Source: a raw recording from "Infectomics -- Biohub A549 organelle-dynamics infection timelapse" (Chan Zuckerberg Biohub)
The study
Live A549 human lung adenocarcinoma cells carrying fluorescent reporters were filmed in 3D over time on Mantis, a combined label-free and light-sheet microscope. With this marker the archive holds 45 dengue fields (five wells) and 9 uninfected fields (one well). Fields of one well can overlap, so they are not independent replicates.

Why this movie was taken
It is one field of a collection on organelle dynamics during infection, not chosen for what it shows. Cells received dengue virus at MOI 5. Left panel: light-sheet fluorescence; green is SEC61B (endoplasmic reticulum), magenta is pAL40, a viral infection reporter. The record does not explain how pAL40 works; from general knowledge, sensors of this kind are anchored in the endoplasmic reticulum and move into the nucleus once the viral protease cuts them. Right panel: label-free phase of the same field, one plane. 67 frames, 30 min apart, 3 to 36 h after infection, taking the archive's 'hours post perturbation' as the first frame; 0.227 µm per pixel. Fluorescence is a projection that may miss part of the cell depth, shown at gamma 0.7 with fixed contrast; bright parts can saturate. No bleaching, drift or focus correction was added.

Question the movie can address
Do the reporter, the endoplasmic reticulum marker and the cells' shape or number change over these hours, and if so when and in which cells?

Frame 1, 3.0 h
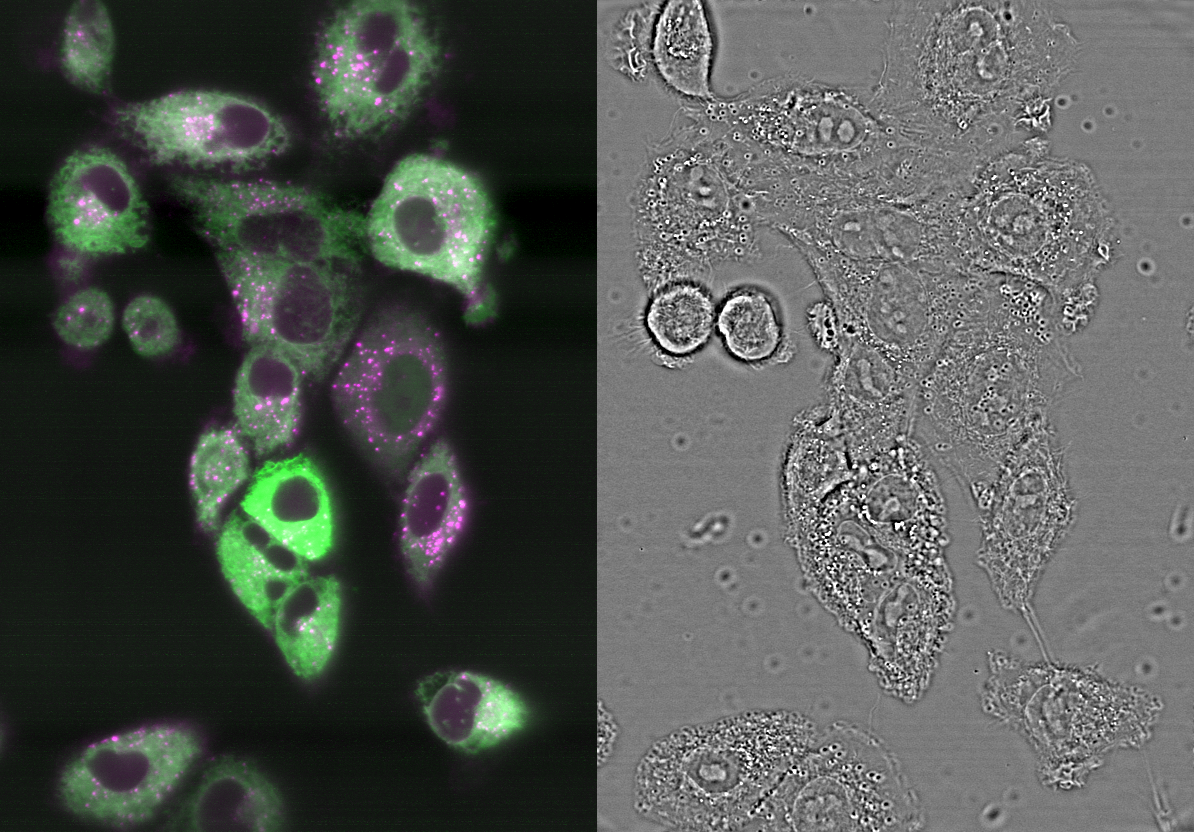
These A549 lung epithelial cells carry a tagged SEC61B, a subunit of the channel through which new proteins enter the endoplasmic reticulum (ER). Dengue depends on this organelle. From other work, the virus enters by endocytosis and its RNA is translated at the ER into one polyprotein, which the viral NS2B-NS3 protease and host enzymes cut. Replication then takes place in remodelled ER membranes. The film asks when pAL40 registers infection, and whether the ER and the cells change with it.

At 3 h most cells look early or uninfected. SEC61B forms a continuous perinuclear ER that thins to a lacy network at the edges and leaves the nuclei dark. Its level varies greatly between neighbours, probably reflecting uneven transgene expression; one large cell has almost none in its cytoplasm. pAL40 sits mostly in cytoplasmic puncta, some clustered beside the nucleus, perhaps in endosomes, lysosomes or aggregates rather than ER. The nuclei hold only a faint haze, the baseline against which any nuclear entry must be judged. Phase shows most cells spread and attached, with distinct nucleoli and many small granules or droplets. Two adjacent round cells may be daughters of a recent division, though poor attachment is also possible.

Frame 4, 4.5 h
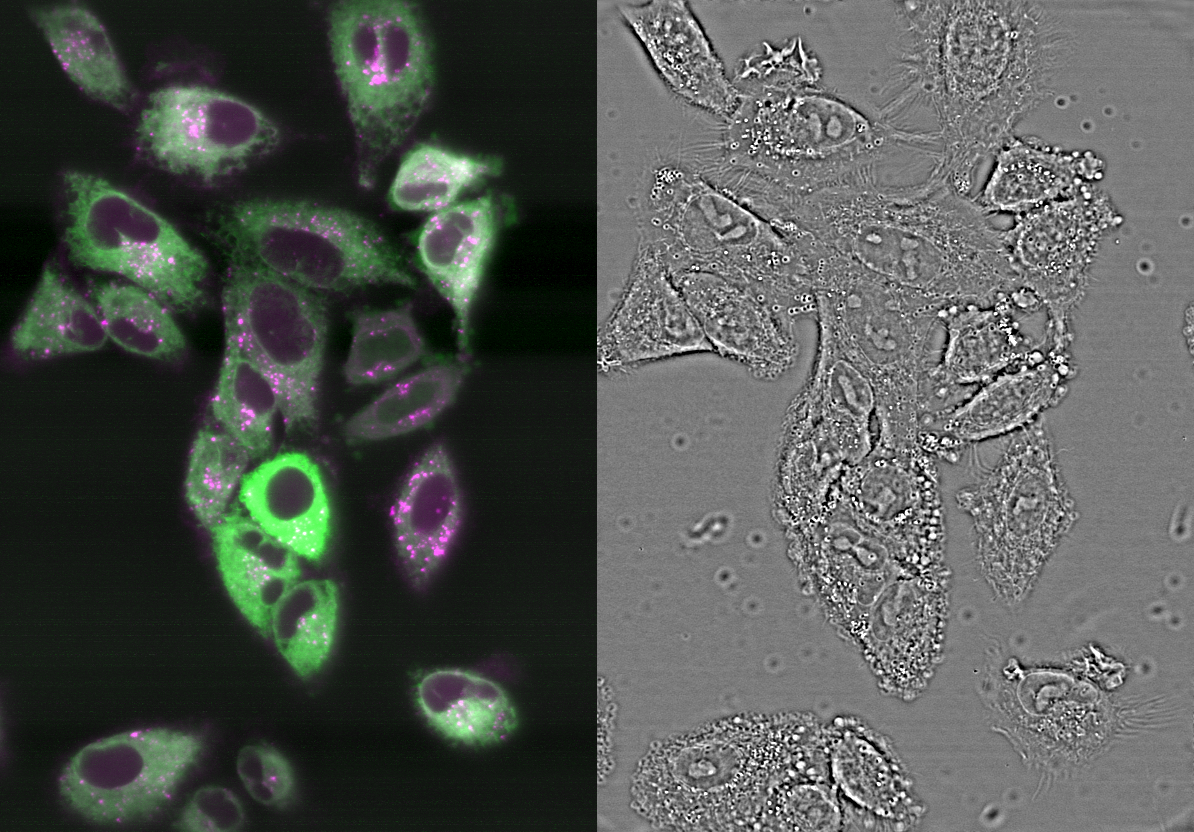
These A549 cells are still cycling: three parents divide within this interval, adding three cells. The large SEC61B-rich cell is spread at 3.5 h and two round daughters at 4.0 h. The SEC61B-poor cell and one at the lower edge of the field round up by 4.0 h and are pairs by 4.5 h. In phase, the SEC61B-poor cell stays tethered by radiating retraction fibres while its ER surrounds a central clear zone, probably the chromosomes and spindle. Daughters respread within about 30 min, and the round pair from 3 h has flattened too, favouring recent division over poor attachment.

Both SEC61B-poor daughters stay dim and both carry pAL40 puncta, so expression level and puncta pass through mitosis. Nuclei, including those of the daughters, still show only baseline pAL40 haze, so no protease activity is registered yet. Whether the dividing cells are infected remains unknown.

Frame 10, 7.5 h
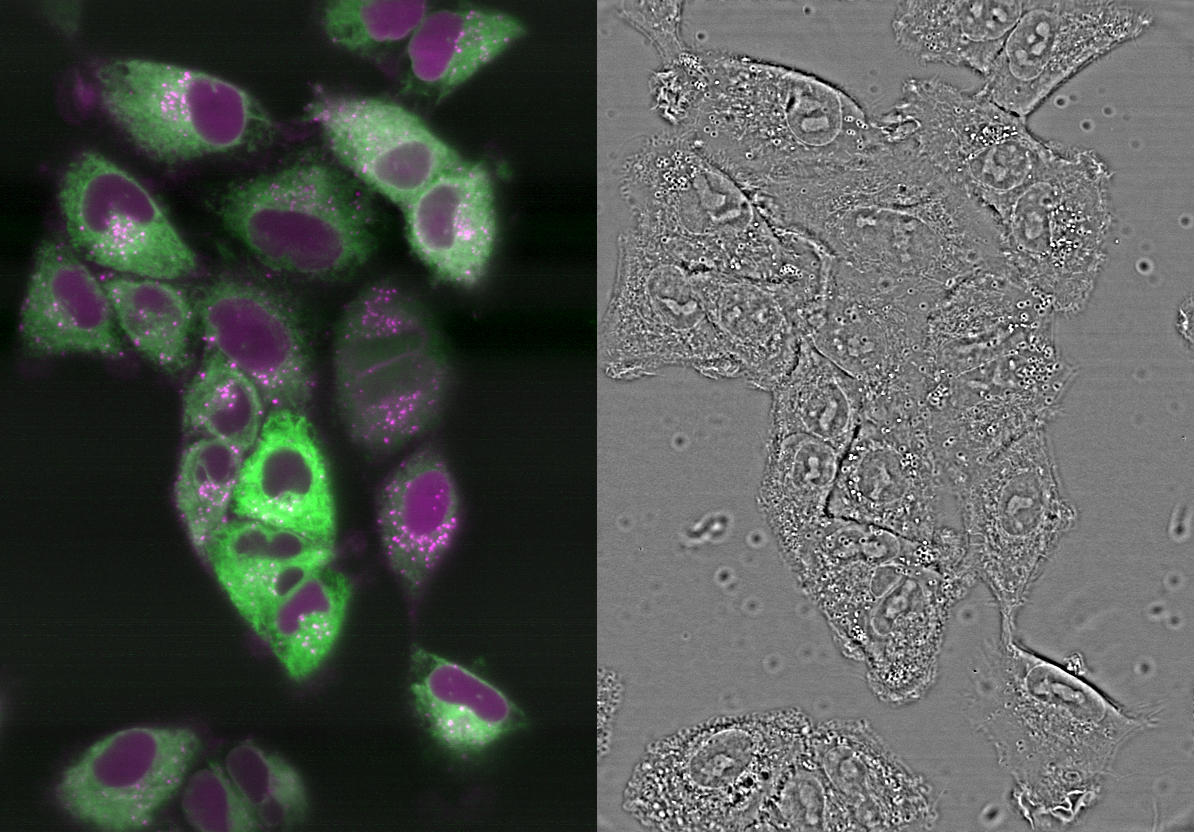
Many A549 nuclei now gain pAL40 signal, the first departure from baseline haze. The rise is gradual, clearest from about 6 h, and uneven: it is strong in the elongated cell rich in puncta, the upper SEC61B-positive cell and several cells at the field's edges, but weak in the brightest SEC61B cell and not evident in the flattened SEC61B-poor daughters. This fits early viral protease cutting the sensor and releasing a fragment into nuclei. Nuclei in uninfected fields stay darker than their cytoplasm at the same hours, so leakage or rising expression is an unlikely cause, although those fields share one well. In other work an ER-anchored dengue protease sensor starts to enter nuclei about 8 h after infection (PMC9640912). Cytoplasmic puncta persist, so they have not simply emptied into the nuclei.

A fourth division occurs: the large cell at the upper edge becomes two rounded daughters by 5.0 h. They bleb at 5.5 h, then respread, and by 7.5 h both have nuclear pAL40; reporter accumulation therefore does not require an undivided cell. The ER shows no consistent remodelling beyond changes in cell spreading.

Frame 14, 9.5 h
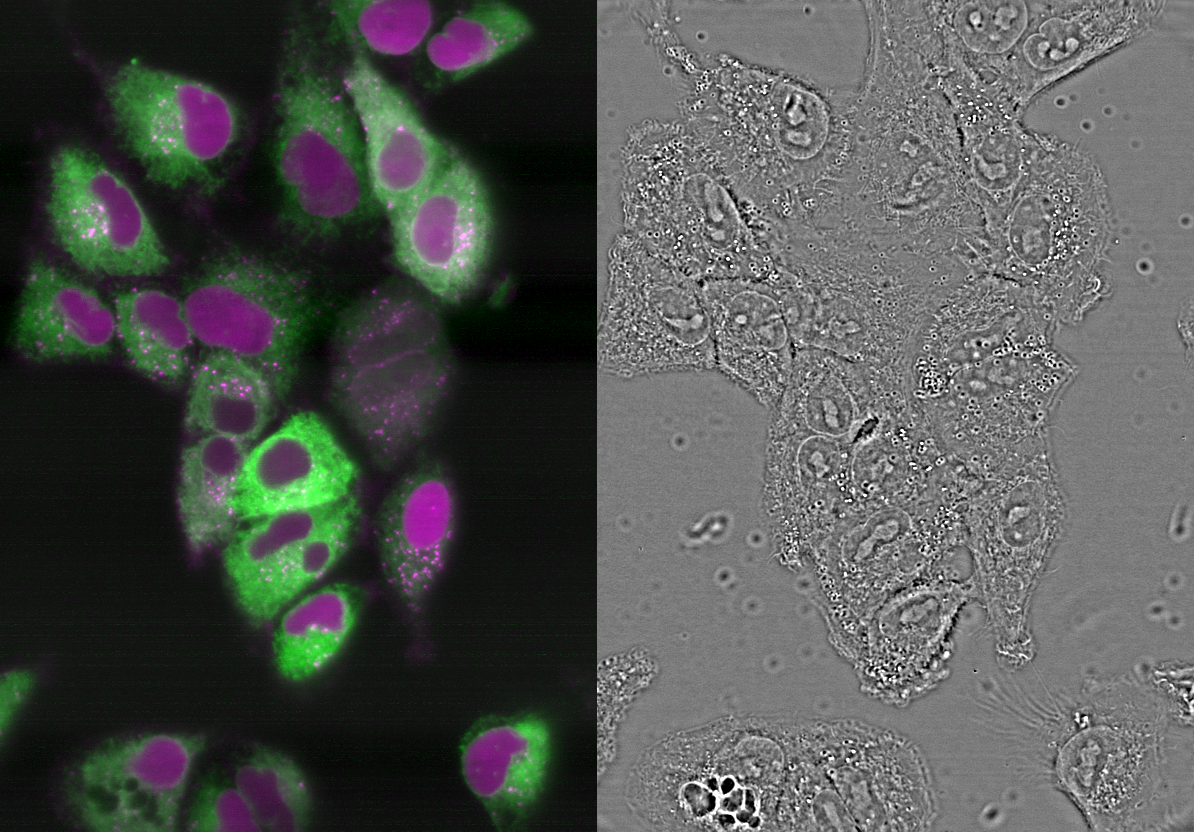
Nuclear pAL40 keeps accumulating in most of these A549 cells, so the rise seen by 7.5 h is sustained: the typical positive nucleus goes from roughly 1.8 to 2.9 times its surrounding cytoplasm. The elongated cell still leads, its nucleus now far brighter than its cytoplasm, and the large cell at the centre of the left-hand cluster climbs steadily. Gains are smaller in the brightest SEC61B cell and its two small neighbours, while the SEC61B-poor daughters keep dark nuclei despite their puncta. Such differences could reflect when each cell's viral protease became active, or simply how much sensor it makes. Uninfected cells at the same hours keep their sensor out of the nucleus, so a virus-dependent step is the better explanation for the breadth of the response.

One cell at the lower edge becomes vacuolated: phase shows compartments growing from about 8.5 h, and by 9.5 h they leave large SEC61B-free holes beside the nucleus. These are probably swollen endosomes or macropinosomes, though dilated ER is not excluded, and one cell cannot tie them to dengue. Elsewhere the ER stays reticular. I see no division or death, only migration, including a cell entering at the edge.

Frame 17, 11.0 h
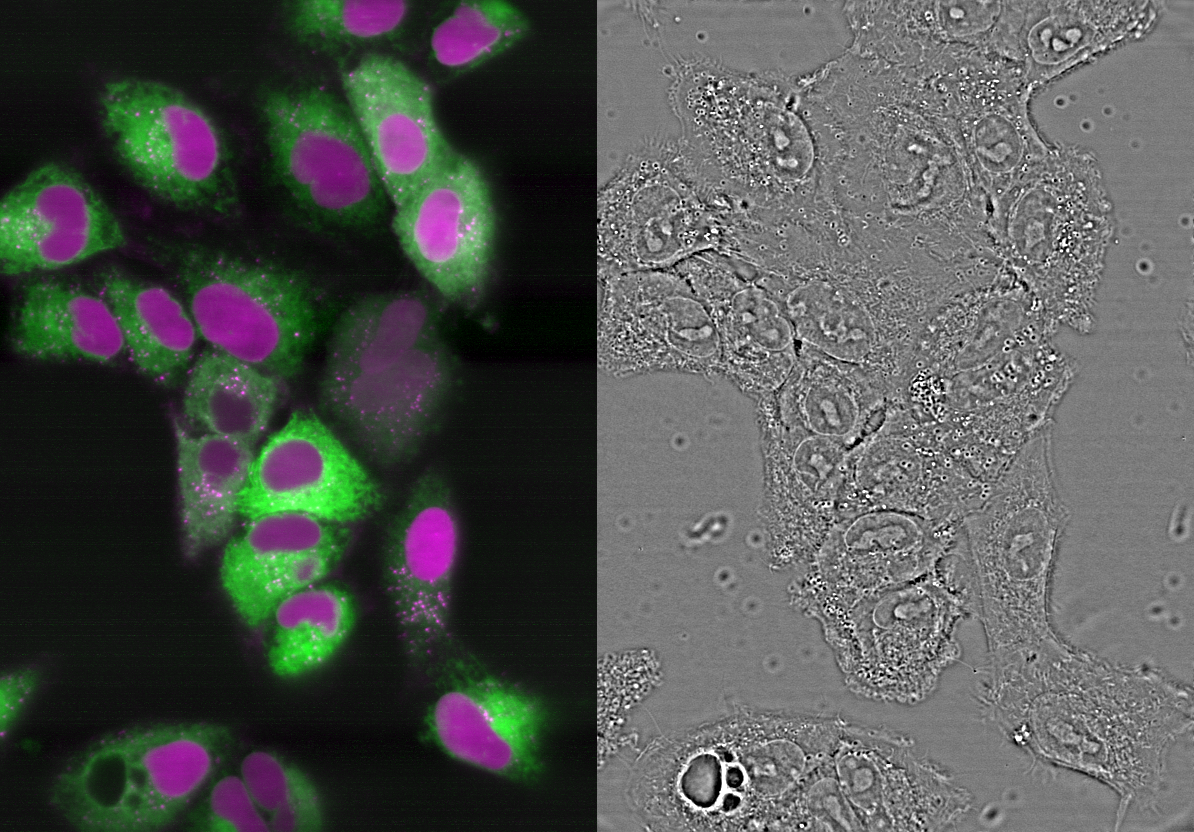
Nuclear pAL40 is still building up, and it now begins in cells that lagged. The SEC61B-poor daughters, whose nuclei were dark at 9.5 h, show nuclei faintly brighter than their cytoplasm by 10.5-11.0 h, clearest in the upper one. The SEC61B-positive pair at the upper right rises more strongly, especially its lower cell, and the brightest SEC61B cell gains modestly. The two small neighbours stay dark despite abundant puncta, so the rise is not uniform across the field. Staggered viral protease activity would explain this, and differences in sensor level may contribute; leakage is unlikely, because uninfected nuclei stay dark at these hours.

In the vacuolated cell, many compartments give way to one large vacuole with a few small ones, probably by fusion and swelling. They exclude SEC61B, while that cell's nucleus keeps its pAL40. Elsewhere the ER remains reticular, shifting only as cells move. The elongated cell and the one below it spread into contact by about 10.5 h. I see no division or death.

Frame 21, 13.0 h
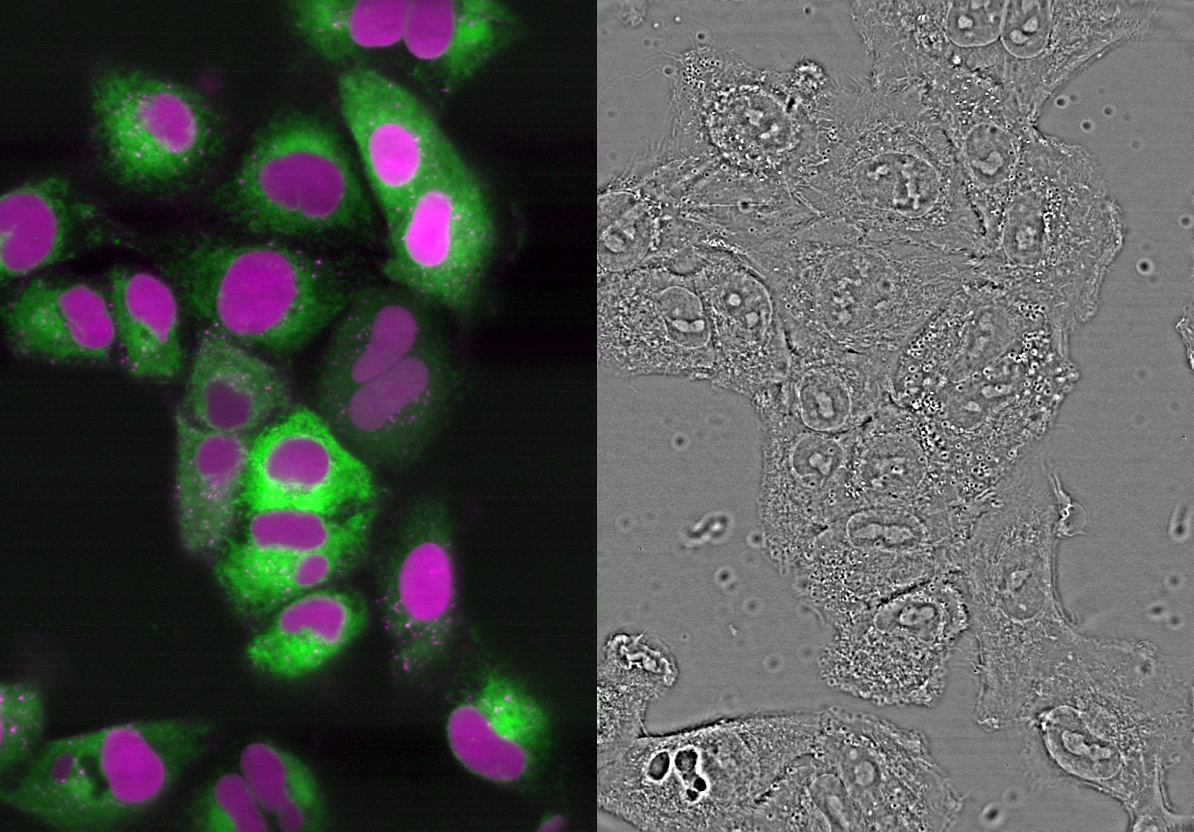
The upper-right SEC61B-positive pair now seems to be moving pAL40 from cytoplasm to nucleus. Between 11.0 and 13.0 h both nuclei brighten steadily, the lower one near saturation, while their diffuse cytoplasmic pAL40 fades and the lower cell's puncta thin out. Puncta thin in many other cells too, and the typical nucleus rises from about 4 to nearly 5 times its surrounding cytoplasm. The SEC61B-poor daughters do the same more weakly: both nuclei now stand out clearly above a dimming cytoplasm. Rising expression alone should brighten both compartments, so this favours release of the sensor and nuclear import, as expected if the viral protease cuts it. Uninfected cells do not make this shift at the same hours, so cleavage without the virus is unlikely. Of the two small neighbours, the lower gains a modest nuclear signal and the upper still lags.

The SEC61B-poor nuclei lie side by side with no clear ER boundary between them. Phase showed a line between the two daughters as they flattened earlier, so they are probably overlapping cells rather than one binucleate cell.

The vacuolated cell's compartments rearrange and then shrink by 13.0 h as it spreads, so the swelling is partly reversible. Elsewhere the ER stays reticular, and I see no division or death.

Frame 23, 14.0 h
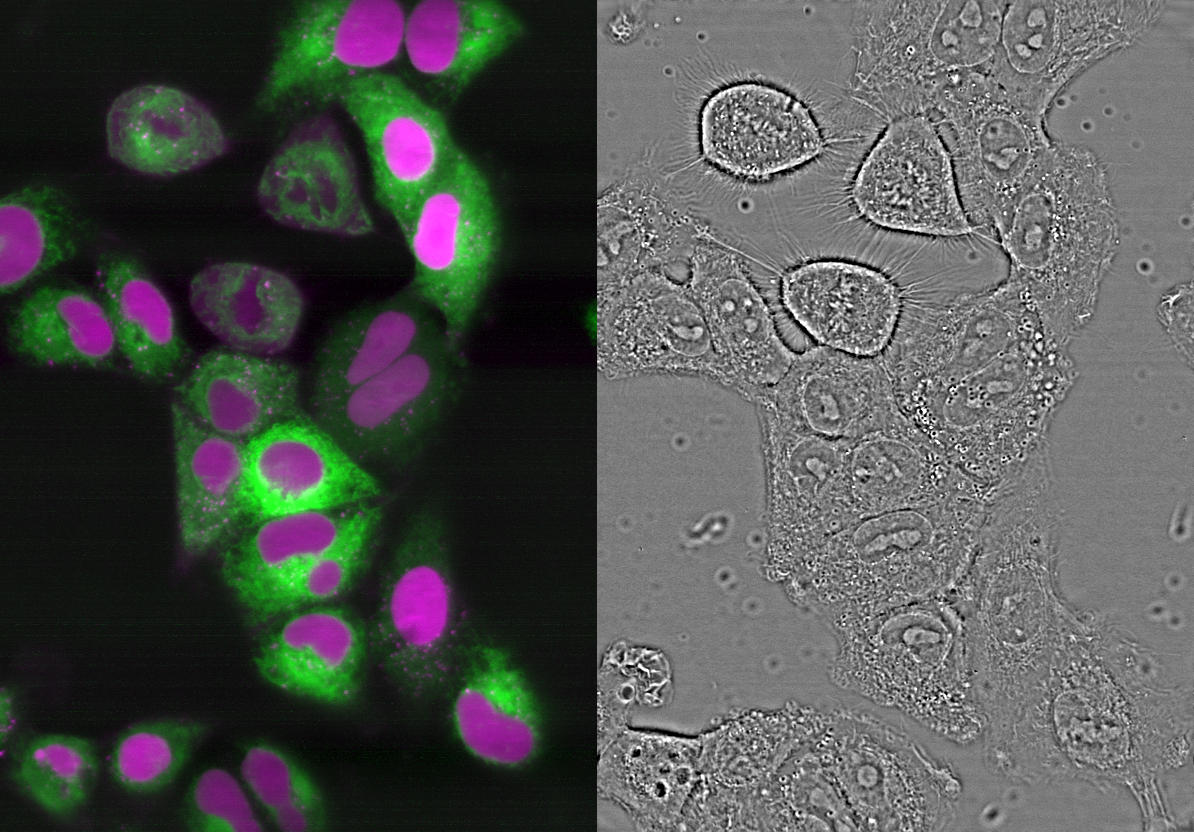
Four A549 cells with pAL40-positive nuclei enter mitosis within an hour, so reporter activation has not blocked the cell cycle in them. The vacuolated cell is round at 13.5 h and has become two daughters by 14.0 h; vacuoles persist through division, mostly in one daughter. Three neighbours in the upper left-hand cluster, still flat at 13.5 h, round up together by 14.0 h, trailing retraction fibres, with ER around elongated clear zones that are probably chromosomes and spindle. This argues against cytopathic detachment. The near-synchrony could be chance or shared cycle timing.

Their nuclear pAL40 disappears because the nuclear envelope presumably breaks down and the fragment disperses; it does not mean protease activity has stopped. The dimmer SEC61B probably reflects ER spread through taller cells, partly beyond the projected depth. In the vacuolated cell's daughters, pAL40 is already nuclear again, consistent with rapid re-import after envelope reassembly. Nuclear signal therefore tracks cell-cycle stage as well as cleavage. Interphase cells change little.

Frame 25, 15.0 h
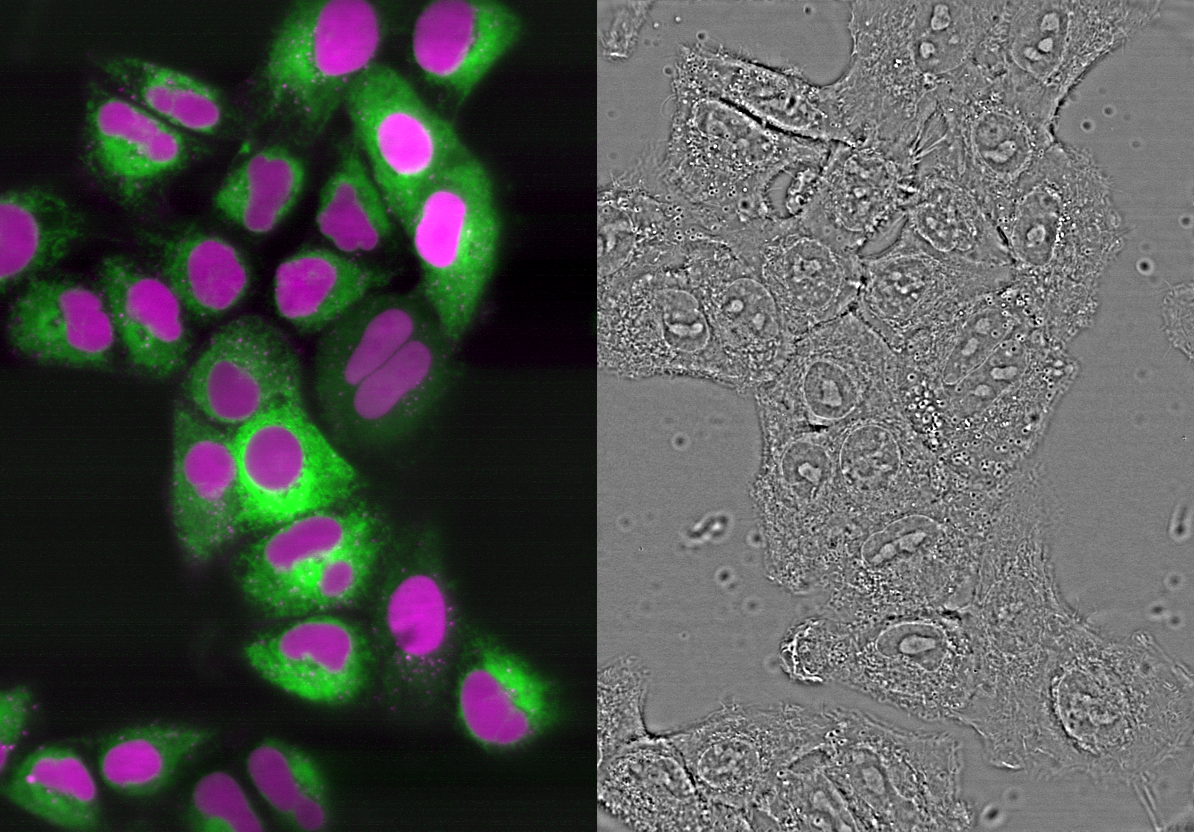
The three rounded A549 cells complete mitosis, each giving two daughters by 14.5 h, which confirms that they were dividing rather than detaching through cytopathic damage. The lower cell's daughters are furthest along at 14.5 h, with broad pAL40-filled nuclei, whereas the right-hand cell's daughters still have small, weak ones. By 15.0 h all six nuclei have enlarged and brightened, some lobed, and the daughters are largely flat.

Recovery this fast probably reflects re-import of fragment already cut before division, once nuclear envelopes reform, rather than a burst of new protease activity. SEC61B also brightens as the daughters flatten and ER again surrounds the nuclei, supporting the view that its mitotic dimming was largely geometric.

The vacuolated cell's daughters lose most of their large compartments as they spread, so the swelling reverses again. The SEC61B-poor pair stays in interphase, its two nuclei closely apposed. Other interphase cells change little, with no clear ER remodelling or death.

